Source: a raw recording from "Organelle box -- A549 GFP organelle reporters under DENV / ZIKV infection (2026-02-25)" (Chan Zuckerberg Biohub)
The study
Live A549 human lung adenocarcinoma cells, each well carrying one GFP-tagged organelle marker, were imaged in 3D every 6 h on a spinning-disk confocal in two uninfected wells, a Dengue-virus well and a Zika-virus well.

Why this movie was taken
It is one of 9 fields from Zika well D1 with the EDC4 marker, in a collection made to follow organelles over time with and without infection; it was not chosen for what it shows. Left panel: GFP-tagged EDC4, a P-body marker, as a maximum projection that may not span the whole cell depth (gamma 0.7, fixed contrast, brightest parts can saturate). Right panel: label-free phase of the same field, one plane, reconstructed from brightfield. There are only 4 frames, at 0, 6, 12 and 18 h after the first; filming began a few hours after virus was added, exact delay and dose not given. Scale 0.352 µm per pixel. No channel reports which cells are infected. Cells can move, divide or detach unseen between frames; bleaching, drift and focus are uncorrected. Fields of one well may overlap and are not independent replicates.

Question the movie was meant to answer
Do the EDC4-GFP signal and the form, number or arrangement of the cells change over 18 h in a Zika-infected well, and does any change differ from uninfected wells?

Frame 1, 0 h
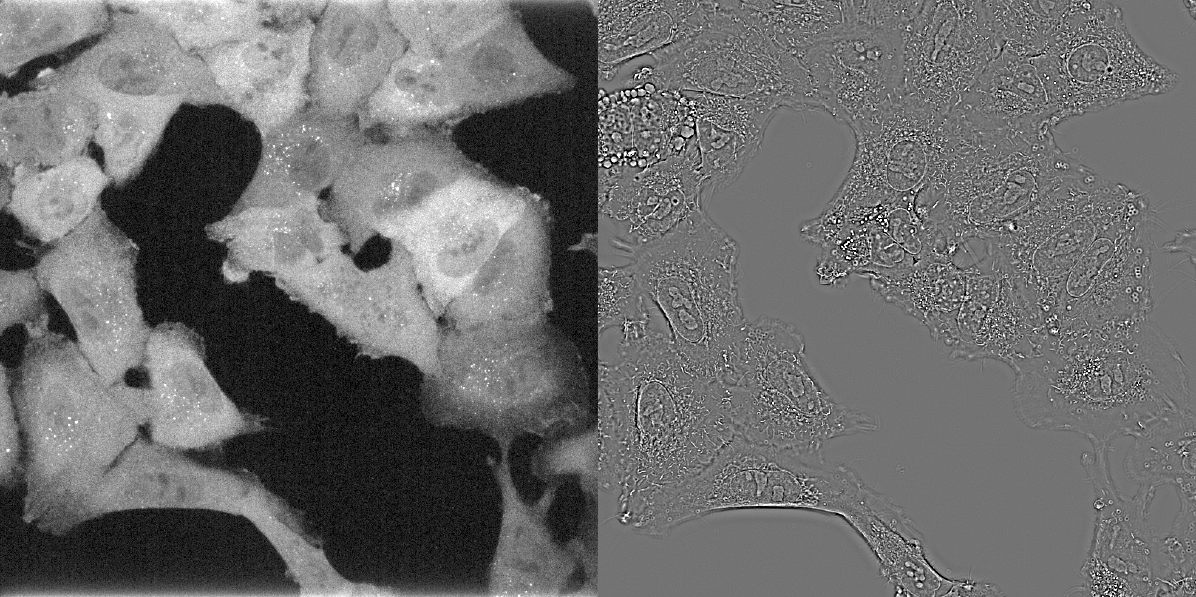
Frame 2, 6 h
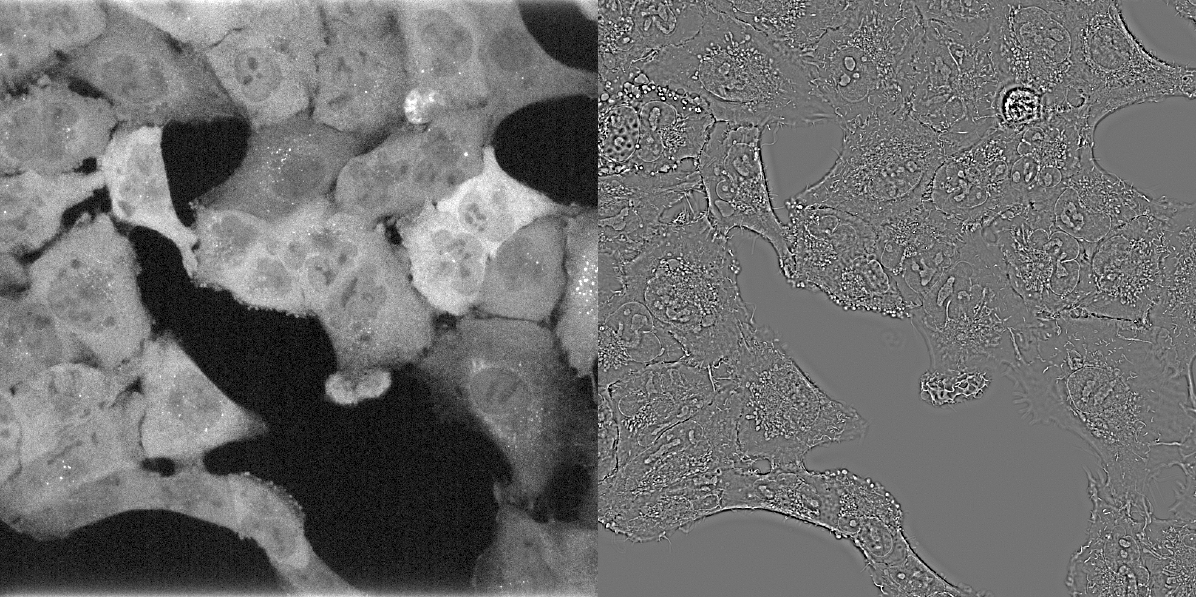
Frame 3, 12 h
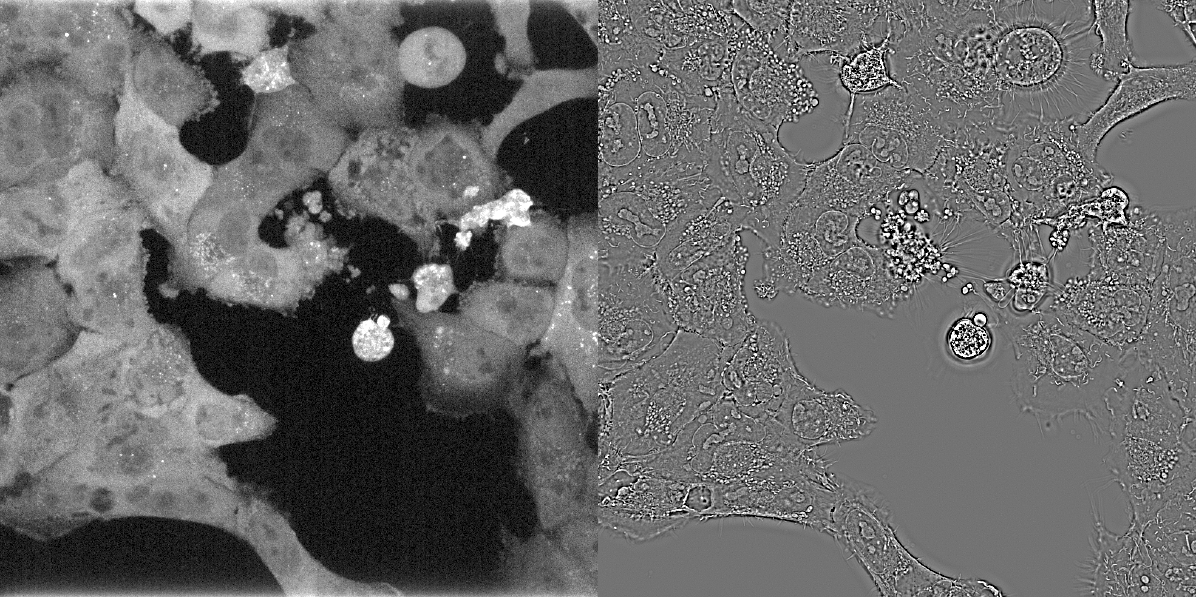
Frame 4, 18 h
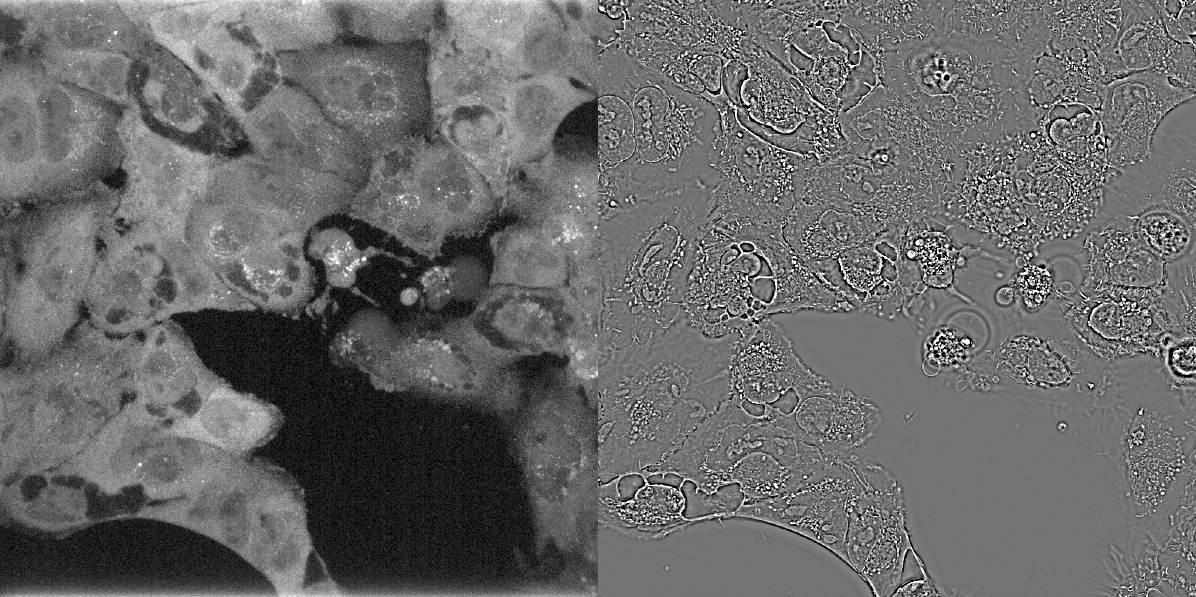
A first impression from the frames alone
EDC4 grains appear before large vacuoles in the same cells, then coarsen beside them. At 12 h these two cells have fine, dense EDC4 meshes next to their nuclei and no large EDC4-free compartments. At 18 h the cells in the same place have brighter, coarser grains in curved rows along the nucleus, and several sharply bounded compartments that exclude EDC4. If they are the same cells, crowding of cytoplasm between large vacuoles cannot explain the first appearance of the grains, although smaller membrane compartments could. The order fits early clustering of P-bodies or of EDC4 at a juxtanuclear membrane site, with swelling of nearby organelles later. Known work places Zika replication vesicles on one side of the nucleus in A549 cells, so recruitment or exclusion at such a site is possible but is inference here. Identity across a 6 h gap is probable, not proven.

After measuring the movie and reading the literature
Bright EDC4 grains precede vacuoles in one cell
In one of two neighbouring lung cancer cells in a Zika-treated well, a cluster of EDC4 grains beside the nucleus was visible six hours before large empty compartments, but most vacuolated cells in the same field lacked such grains, and what the grains are was not tested.

The claim was that EDC4 grains appear before large vacuoles in the same two cells, then coarsen. It holds in 1 of the 2. Its mechanism is untested: there are no z-slices, free fluorophore, untagged control or infection marker.

Grains are visible beside both nuclei at 12 and 18 h. Relative to each cell's bright cytosol, peak brightness at 6, 12 and 18 h is 1.25, 1.40, 1.45 (upper) and 1.12, 1.29, 1.71 (lower). The 12 h values are not unusual: uninfected windows reach 1.32-1.46 at the 95th percentile, and Zika and dengue windows at 0 h go higher. Coarsening is clear only in the lower cell, where the largest grain goes from 22 to 70 px. In the upper cell grain number falls and area fraction is flat.

Large EDC4-free compartments appear only in the lower cell: none at 12 h, five of about 5-45 µm2 at 18 h, with phase outlines. A maximum projection can hide a vacuole under cytosol, so absence at 12 h is not proven; the single phase plane shows none.

In ZIKV_5 one cell has grains at 6 and 12 h and vacuoles at 18 h, and a weaker group is similar. ZIKV_4 overlaps it. This is one more site in the same well, picked because it fits. Larger spots rise in three Zika movies and not in two uninfected or one dengue movie, but vacuole rims and dimming can add to the count.

The order does not amount to a link. By eye, about 2 of about 8 vacuolated cells at 18 h have coarse grains; one cell has compartments at 12 h without a grain cluster, and a cell ringed with grains has no large vacuoles.

The juxtanuclear zone is granular in phase at 6 h. Grain and phase texture overlap in the upper cell (0.56 at 12 h) but weakly in the lower one (0.17), whose dim area also falls at 12 h. Nearly GFP-negative cells in ZIKV_4 have similar granules with roughly half the grains' excess, so autofluorescence or residual GFP may contribute. I favour modest enrichment in an existing organelle-rich zone with separate vacuolation (about 45%, inference).

The record reports nothing on this. The nearest opened paper shows perinuclear Zika replication compartments by ER marker; Zika vacuoles are known, and a review says flaviviruses disrupt P-bodies. What remains new is a sequence in one or two cells.

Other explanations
1. Autofluorescence under the GFP (about 20%). For: nearly GFP-negative cells in ZIKV_4 show juxtanuclear granules with top peaks 0.21-0.27 over about 0.05, an excess of about 0.16-0.22 against about 0.27-0.39 for the grains; dead cells are granular and bright. Against: grain excess is larger, and those granules may be residual EDC4-GFP.
2. EDC4 or P-bodies clustering at a Zika replication site (about 15%). For: perinuclear Zika compartments in HeLa cells (PMC10754076). Against: no viral marker; grains as bright occur at 0 h and in uninfected wells.
3. Exclusion by packed organelles, or thickness and projection (about 15%). For: holed mesh in the upper cell. Against: peaks of 1.4-1.7x own plateau.
4. Different cells at the site, or noise (about 5%). For: 6 h gap. Against: nuclear layout and contiguous clusters.

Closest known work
Nearest opened: PMC10754076 (passages). Zika gathers host ER into perinuclear main replication compartments, imaged live in HeLa cells. Same: clustering beside the nucleus. Differs: ER marker; no P-body match in the passages returned. Left as new: only the order of EDC4 grains and vacuoles, in one or two cells.
PMC9555206 (passages): Zika-induced vacuoles in neural progenitors; cites ER-derived vacuolation and paraptosis-like death in other cells. Same: large vacuoles. Differs: no P-body marker.
PMC3939463 (passages): review saying P-bodies are disrupted in flavivirus infection, which runs against more P-bodies here; its reference list gives Chahar 2013 (LSM1, GW182, DDX3, DDX6 and XRN1 recruited to West Nile replication sites) and Emara & Brinton 2007, neither opened.
PMC11841009 (passages): ZFP36L2 and XRN1 with viral RNA and NS3 in replication complexes; EGFP-Dcp1a in A549. No EDC4 time order.
PMC6613768 (passages): Zika and stress granules; YB1 in replication complexes.
PMC7508361 (search abstract only): caspase-independent effects of Zika in myoblasts.

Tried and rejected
A check gave no output; replaced by a check. Smooth-cytosol control boxes in a check took in cell edges and were discarded. RMS texture is dominated by edges; its adverse values are reported but decide nothing. The first low-GFP box took in a bright neighbour in frames 1-3; replaced by a masked measure. A check found no searches left, so Zika replication geometry in A549 was not checked. The count of about 8 vacuolated cells is by eye and unblinded, and cells were not tracked back one by one.

